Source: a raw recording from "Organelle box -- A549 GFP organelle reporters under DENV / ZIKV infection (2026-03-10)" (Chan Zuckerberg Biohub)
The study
Live A549 human lung adenocarcinoma cells, each well carrying one GFP-tagged organelle marker, were imaged in 3D every 6 h on a spinning-disk confocal, in two uninfected wells, a Dengue-virus well and a Zika-virus well. The collection allows organelles and cell shape to be compared between infected and uninfected cells over time.

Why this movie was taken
It is one of 16 fields with this marker from the Zika well (D2); it was not chosen for what it shows and may be uneventful. Left panel: GFP-tagged H2BC21, a chromatin marker, as a maximum projection that may not span the whole cell depth (gamma 0.7; brightest parts can saturate). Right panel: label-free phase of the same field, one plane. Scale 0.353 µm per pixel. There are only 4 frames, at 0, 6, 12 and 18 h after the first; filming began a few hours after virus was added, dose not given. No channel reports which cells are infected. Cells can move, divide or detach unseen between frames. Bleaching, drift and focus are not corrected. Fields of one well may overlap and are not independent replicates.

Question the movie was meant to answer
In a well given Zika virus, do the chromatin, number and shape of the cells change over 18 h, and if so how, compared with uninfected wells?

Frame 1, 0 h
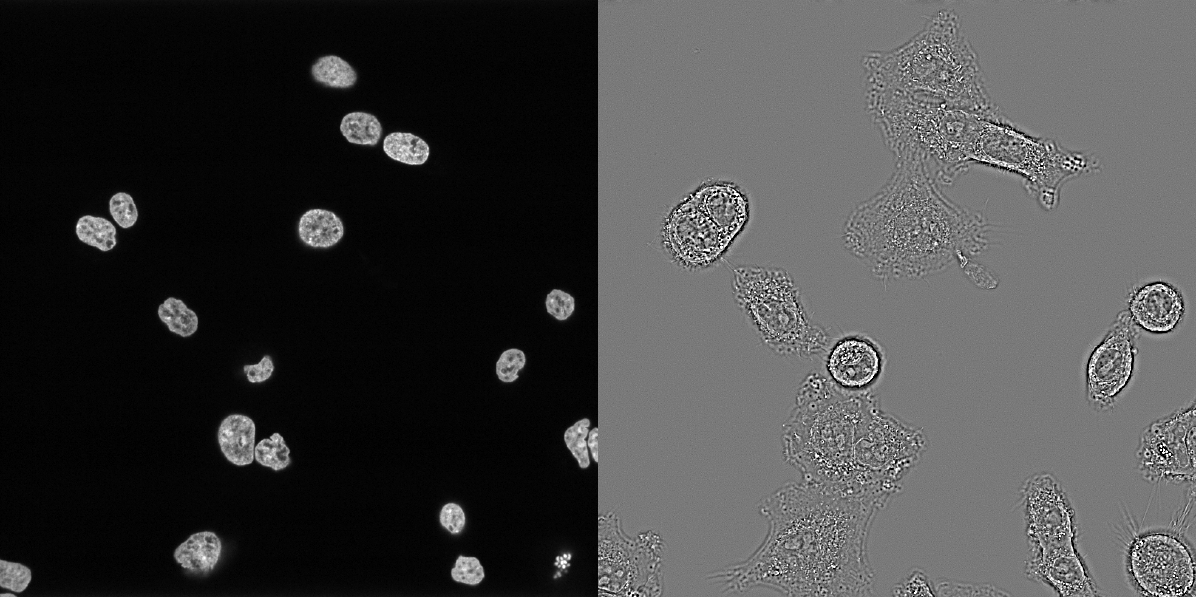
These are A549 lung adenocarcinoma cells, and GFP-tagged histone H2BC21 is built into their nucleosomes, so its pattern maps how DNA is packed. In interphase, dense heterochromatin alternates with looser chromatin and histone-poor nucleoli; at mitosis the chromatin condenses and the cell rounds up. In other work, A549 cultures double in roughly a day, so 18 h could include divisions. Zika virus is an RNA virus that replicates on remodelled ER membranes around the nucleus, so chromatin changes would probably be indirect, through nuclear deformation, cell-cycle disturbance or death.

The culture is sparse and almost entirely in interphase: most nuclei have mottled chromatin, a defined rim and dark nucleolar gaps. Many cells are flat and spread, some touching neighbours. A large round cell near the lower edge is probably in prometaphase or metaphase: its chromatin is a compact cluster of bright clumps, and retraction fibres still anchor it to the substrate. Nuclear fragmentation in a dying cell is a less likely alternative. Several other cells are compact or rounded but keep interphase-like nuclei, one of them indented, so they may be newly divided, weakly attached or stressed. One spread cell's nucleus is strongly lobed, which is common in this cancer line. None of this identifies infection, and this frame already postdates virus addition.

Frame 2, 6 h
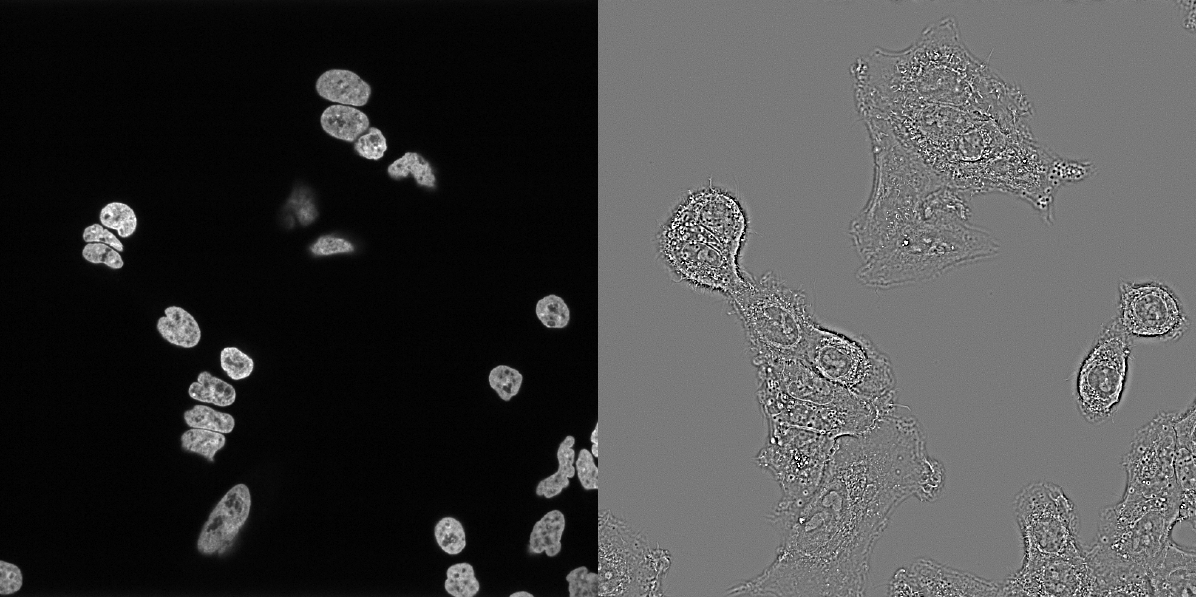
The cells are proliferating and spreading, with no visible sign of widespread death. Visible nuclei rise from about 19 to about 26, although some at the edges may have migrated in. The round cell with clumped chromatin near the lower edge is gone; two interphase nuclei in flat cells now lie nearby and are probably its daughters, which favours mitosis over the fragmentation alternative.

Other divisions probably occurred between frames: the left-hand pair is now three nuclei, two of them pressed face to face, and the large nucleus of the spread central cell is replaced by two, one blurred and dim, perhaps from lying partly outside the imaged depth. Below them, a pair has become a stack of three, two closely parallel like sisters. The uppermost group has also gone from three nuclei to four: where one elongated cell lay, there is now a small round nucleus and a folded one, in a broader, flatter sheet.

The small round cell has joined the stack's cluster and is flattening, its indented nucleus now fuller, so it was probably weakly attached or newly divided. Every resolved nucleus shows interphase chromatin. Any infection has not stopped division across this field, but infected cells cannot be identified.

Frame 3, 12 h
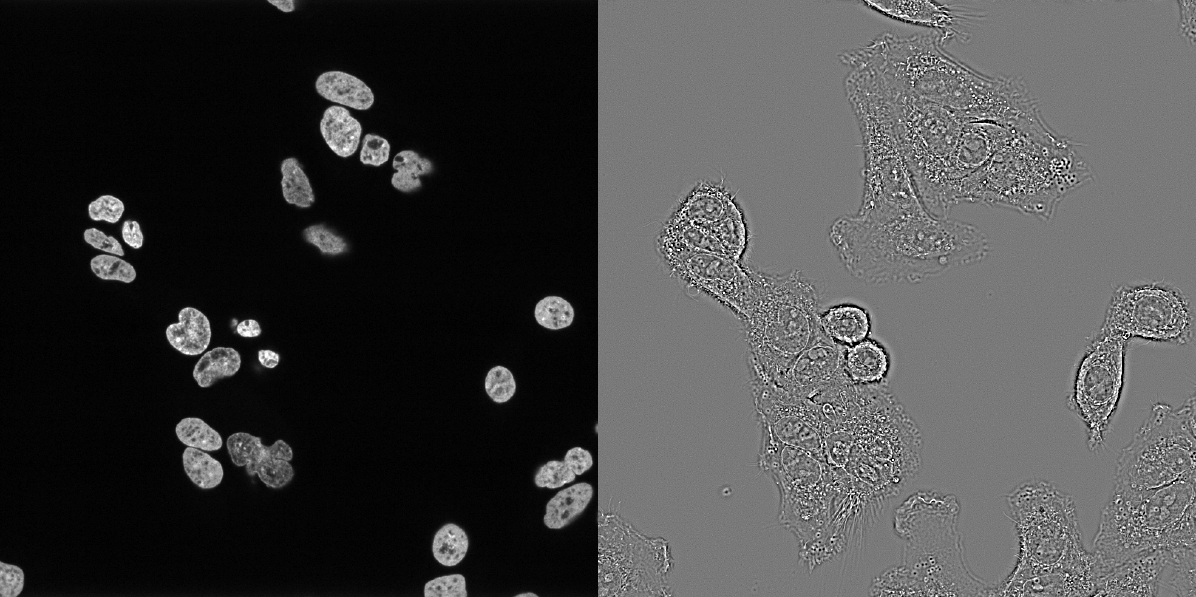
The cells are still cycling: the compact cell beside the central cluster has probably just divided, since two small, round, touching cells now sit in its place. Their small nuclei hold dense chromatin but already show a rim and internal gaps, fitting telophase or early G1 better than apoptotic collapse. A chromatin speck beside one may be a micronucleus from a missegregated chromosome. This makes the earlier "newly divided" explanation for the parent cell less likely.

The upper nucleus of the left-hand group also appears replaced by two smaller ones, probably another division. The presumed sisters in the stack have become smoother and fuller, as early interphase nuclei do.

Below, the large spread cell has probably drawn back into the cluster, leaving retraction fibres, and its elongated nucleus appears to have become multilobed. Cytoskeletal forces or a failed mitosis could explain this; Zika-induced deformation is possible, but lobing was present in this line from the start. The dim central nucleus is now clear, supporting a depth effect. Visible nuclei total about 27, so growth here is nearly balanced by exits at the edges.

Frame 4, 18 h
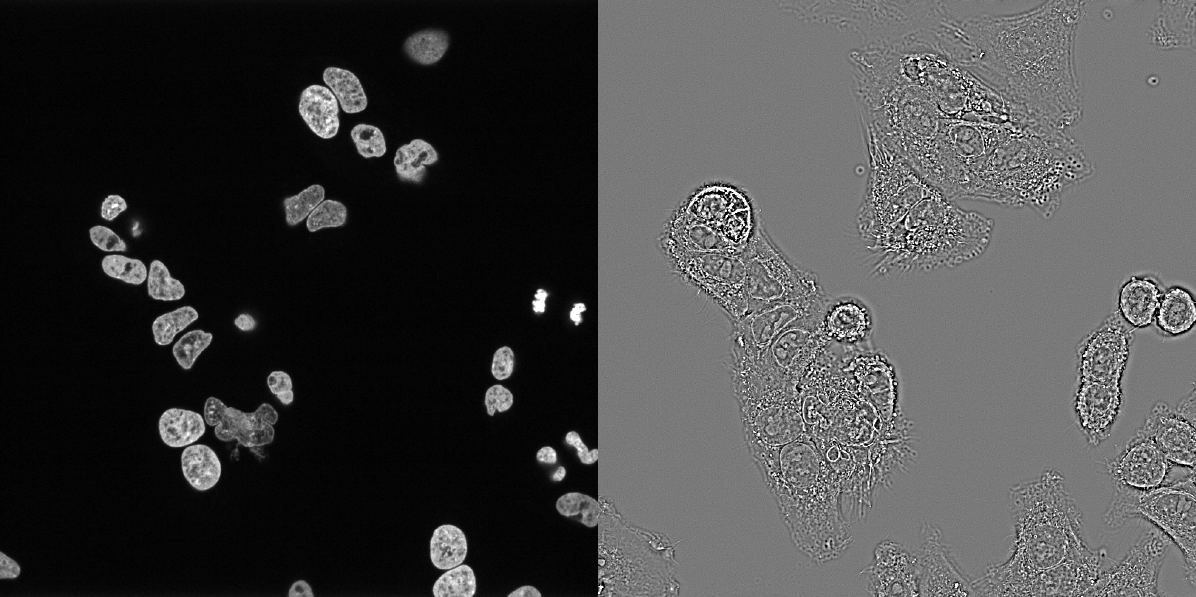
The culture is still dividing, and one cell is caught in the act. In the right-hand pair, the upper cell is two touching round cells, each with a compact chromatin mass, the masses about 14 µm apart, so its genome has segregated and it is in telophase. In place of the lower cell, a waisted pair holds two interphase nuclei, probably sisters. In the left-hand chain, two nuclei have become three, probably another division.

Other divisions look faulty. At the lower right, where one spread cell held two abutting nuclear lobes, two compact cells now hold small, dense chromatin: a dumbbell in one, a round nucleus plus a separate fragment in the other. This probably follows an uneven or incomplete segregation, though the field edge cuts the dumbbell.

At the chain's top, a sharply bounded, rounded and vacuolated body now encloses both a shrunken, irregular nucleus and a faint chromatin scrap. They lie where the two small nuclei were 6 h ago, so both presumed daughters are probably dying, or being digested inside a neighbour, though depth could hide chromatin. One small round cell has probably joined the cluster, where a nucleus carries a bud; the other stays round with a small, blurred nucleus. The multilobed nucleus is more distorted, with trailing chromatin strands.

Zika causes vacuoles (PMC7697661) and mitotic errors with micronuclei and death of daughters (PMC5180086) in neural progenitors, but without an infection marker neither can be attributed to it here.

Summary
A549 cells grow by duplicating their chromatin, condensing it, segregating it and spreading again. GFP-H2BC21 in the nucleosomes reports each stage. At 0 h the sparse culture was almost all in interphase, with one round cell probably in prometaphase or metaphase. By 6 h that cell had probably become two flat interphase cells, and added, closely packed nuclei in four other groups suggested further divisions. By 12 h a compact cell had probably given two small round daughters with dense chromatin; together they carried about the parent's histone signal. At 18 h one cell of the right-hand pair was in telophase, and its neighbour had become two nuclei, probably sisters. Visible nuclei rose from about 19 to about 26, 27 and then roughly 30, through division plus movement across the edges.

Most cells kept or regained a spread shape and mottled interphase chromatin. A few did not: one nucleus became progressively lobed from 12 to 18 h. At 18 h a vacuolated body held a shrunken nucleus and a chromatin scrap, suggesting local death or engulfment, and two compact cells at the lower right held a dumbbell-shaped nucleus and a nucleus with a fragment, suggesting a faulty division.

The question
Partly answered for change over time; no Zika effect can be shown from this field. Cell number rose, mostly by 6 h, and division was still under way at 18 h. Cells in the left-hand chain and cluster spread and came into contact, while a minority stayed or became round. Chromatin remained interphase-like in most cells, with the exceptions above. There was no field-wide condensation, fragmentation or cell loss.

Uninfected fields from the same experiment look broadly alike. By one rough automated count, nuclei rose 1.4- to 1.9-fold over 18 h in four uninfected fields, and 1.9-fold here and 1.6-fold in another field of the Zika well. Uninfected cells also showed multilobed nuclei with small satellite fragments, and a late division with stray chromatin. Those abnormalities therefore do not need infection, although so few fields cannot exclude a change in their frequency. In other work, wild-type A549 cells given a low Zika dose kept their confluency for six days, protected by RIG-I signalling (PMC7349056), so continued growth does not mean that infection failed. Infected cells are unmarked, and the first frame postdates virus addition.

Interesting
1. The multilobed nucleus grew more distorted from 12 to 18 h and trailed chromatin strands, while its cell had drawn back on retraction fibres. It is probably the elongated nucleus of 6 h, since area (about 330 µm²) and histone signal were similar at 6 and 12 h. This could mean failed segregation, or actomyosin pulling on a weak lamina. The change is clear; the cause is uncertain, and an uninfected field also had multilobed nuclei. Imaging every few minutes with lamin, tubulin and viral-antigen labels would separate these.

2. The vacuolated body at the top of the left-hand chain encloses what are probably both daughters of a nucleus that divided between 6 and 12 h. Their histone signals had matched the parent's in sum at 12 h, then fell by about 40% and 85% by 18 h. Death after division would fit, as would entosis, in which a living cell is internalised by its neighbour and may divide there before it dies or escapes (PMC7563411). Confidence is low, because chromatin may also have left the imaged depth. Membrane and lysosome labels in 3D, with ROCK inhibition, would test it.

3. Both cells of the right-hand pair appeared to divide within the same 6 h window, after at least 12 h in interphase during which their nuclei enlarged and gained histone signal. They may be sisters with inherited cycle timing. Confidence is moderate for the timing and low for the kinship. Lineage tracking with a FUCCI reporter, in infected and uninfected wells, would test it.

